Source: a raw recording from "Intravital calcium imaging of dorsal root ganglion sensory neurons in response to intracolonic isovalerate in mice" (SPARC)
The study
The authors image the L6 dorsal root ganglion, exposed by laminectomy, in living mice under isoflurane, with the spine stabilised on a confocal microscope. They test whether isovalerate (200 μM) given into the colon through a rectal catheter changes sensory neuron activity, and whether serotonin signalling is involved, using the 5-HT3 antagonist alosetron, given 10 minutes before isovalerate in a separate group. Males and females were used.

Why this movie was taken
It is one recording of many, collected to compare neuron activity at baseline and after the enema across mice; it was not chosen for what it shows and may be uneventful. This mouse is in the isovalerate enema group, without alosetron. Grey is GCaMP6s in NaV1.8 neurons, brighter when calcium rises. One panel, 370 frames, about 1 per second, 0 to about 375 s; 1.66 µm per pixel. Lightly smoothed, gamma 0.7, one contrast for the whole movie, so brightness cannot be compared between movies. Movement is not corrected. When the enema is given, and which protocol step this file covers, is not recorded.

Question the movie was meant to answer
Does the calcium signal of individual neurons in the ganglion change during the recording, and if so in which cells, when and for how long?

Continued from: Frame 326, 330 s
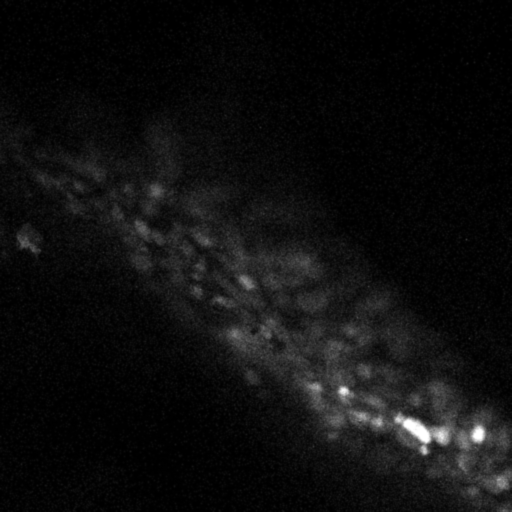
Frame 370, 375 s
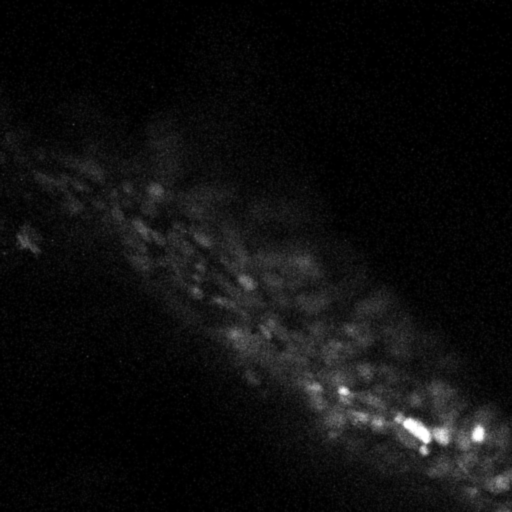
A few neurons keep firing separately to the end. The one touching the small bright soma gives its clearest late transient, rising from 336 s, peaking at about 340 s and falling by 343 s. The small soma between the elongated profile's round neighbour and the bright soma near the edge of view fires near 347 s. A mid-ganglion soma doubles at about 365 s and clears by 370 s, and the broad outer-margin soma that fired at 151 and 243 s rises again at 368 s. The faint profile beside the axon-bundle neuron flashes at 358 and 367 s.

These starts are scattered, and the two-volley episode has not returned. The elongated profile and the small bright soma keep their signal throughout, which favours strong reporter expression or sustained high calcium, though saturation may hide changes. The isolated mid-ganglion soma ends at less than half its initial signal.

Across the recording, some thirty sites show transients of about 3 to 25 s. Most occur independently, except around 200 to 224 s, when many cells fire together. That points to a passing shared input, but without the enema time or the cells' targets it cannot be tied to isovalerate.

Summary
The L6 ganglion holds the somata of sensory neurons, only a minority of which serve the colon (under 10% in other work, PMC6513768). When spikes invade a NaV1.8 soma, calcium enters and GCaMP6s brightens; extrusion, uptake and the reporter's own kinetics then shape the decay. For most of the recording a small set of neurons fires independently. One mid-ganglion neuron is raised from about 12 to 35 s and again from 51 to 72 s. A neuron at the axon-bundle end fires at 76 to 95 s and 259 to 268 s, and a soma cut by the edge of view at 82 to 95 s. A small soma near the elongated profile's round neighbour fires many times, longest from 266 to 280 s. Against this background comes one coordinated episode. Nine or more scattered neurons brighten within about 4 s near 200 to 203 s, largely the same cells fire again near 209 to 212 s, and a few others rise later and fade by about 240 s. Single cells then fire until the end. The elongated profile and a few other bright somata never show a clear transient.

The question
The movie answers this well for cells that are neither very dim nor near saturation. Calcium changes in about thirty places, for roughly 3 to 25 s each. Most events are unsynchronised. The exception is the episode from 200 to 224 s, when up to twelve sites rise within about 5 s, against at most nine in a thousand randomly time-shifted versions of the same traces. The tissue moves by less than 1 µm during it and steady bright cells change by less than 4%, so focus does not explain it. Less certain cases are the dim cell beside the isolated soma at 106 to 115 s, which coincides with a shift of about 1 µm, and the slight rises shared by several cells near 82 s. Without the enema time or the cells' targets, no event can be attributed to isovalerate.

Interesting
First, largely the same neurons, spread along about 0.7 mm, fired in two volleys about 10 s apart. A recurring shared input, such as a colon or bladder contraction or a body movement, is the likeliest cause; coupling through satellite glia, which colonic inflammation strengthens in other work (PMC4602093), could contribute, but silent cells lie between the active ones. I am confident of the synchrony, not of its cause. Another isovalerate mouse with a similar number of active sites showed no grouping beyond chance, so it is not a constant feature of the group. Recording colonic and bladder pressure, muscle activity and the enema time, with and without a gap-junction blocker, would help.

Second, neurons differ in firing style. The first mid-ganglion neuron gives plateaus of about 20 s, whereas a faint profile beside the axon-bundle neuron gives about fifteen uniform flashes of a few seconds at irregular intervals of 7 to 63 s. Long spike trains against single spikes or short bursts could explain this, as could different calcium clearance. I am fairly sure of the difference, but not why. Nerve stimulation with known spike numbers, with and without blocking mitochondrial uptake, could separate these.

Third, the isolated mid-ganglion soma loses more than half its signal, steadily from start to end, while surrounding tissue falls by only a few per cent. Falling resting calcium or that cell's slow drift out of focus could explain it; general bleaching is unlikely. A calcium-insensitive co-label and volumetric imaging would distinguish these.

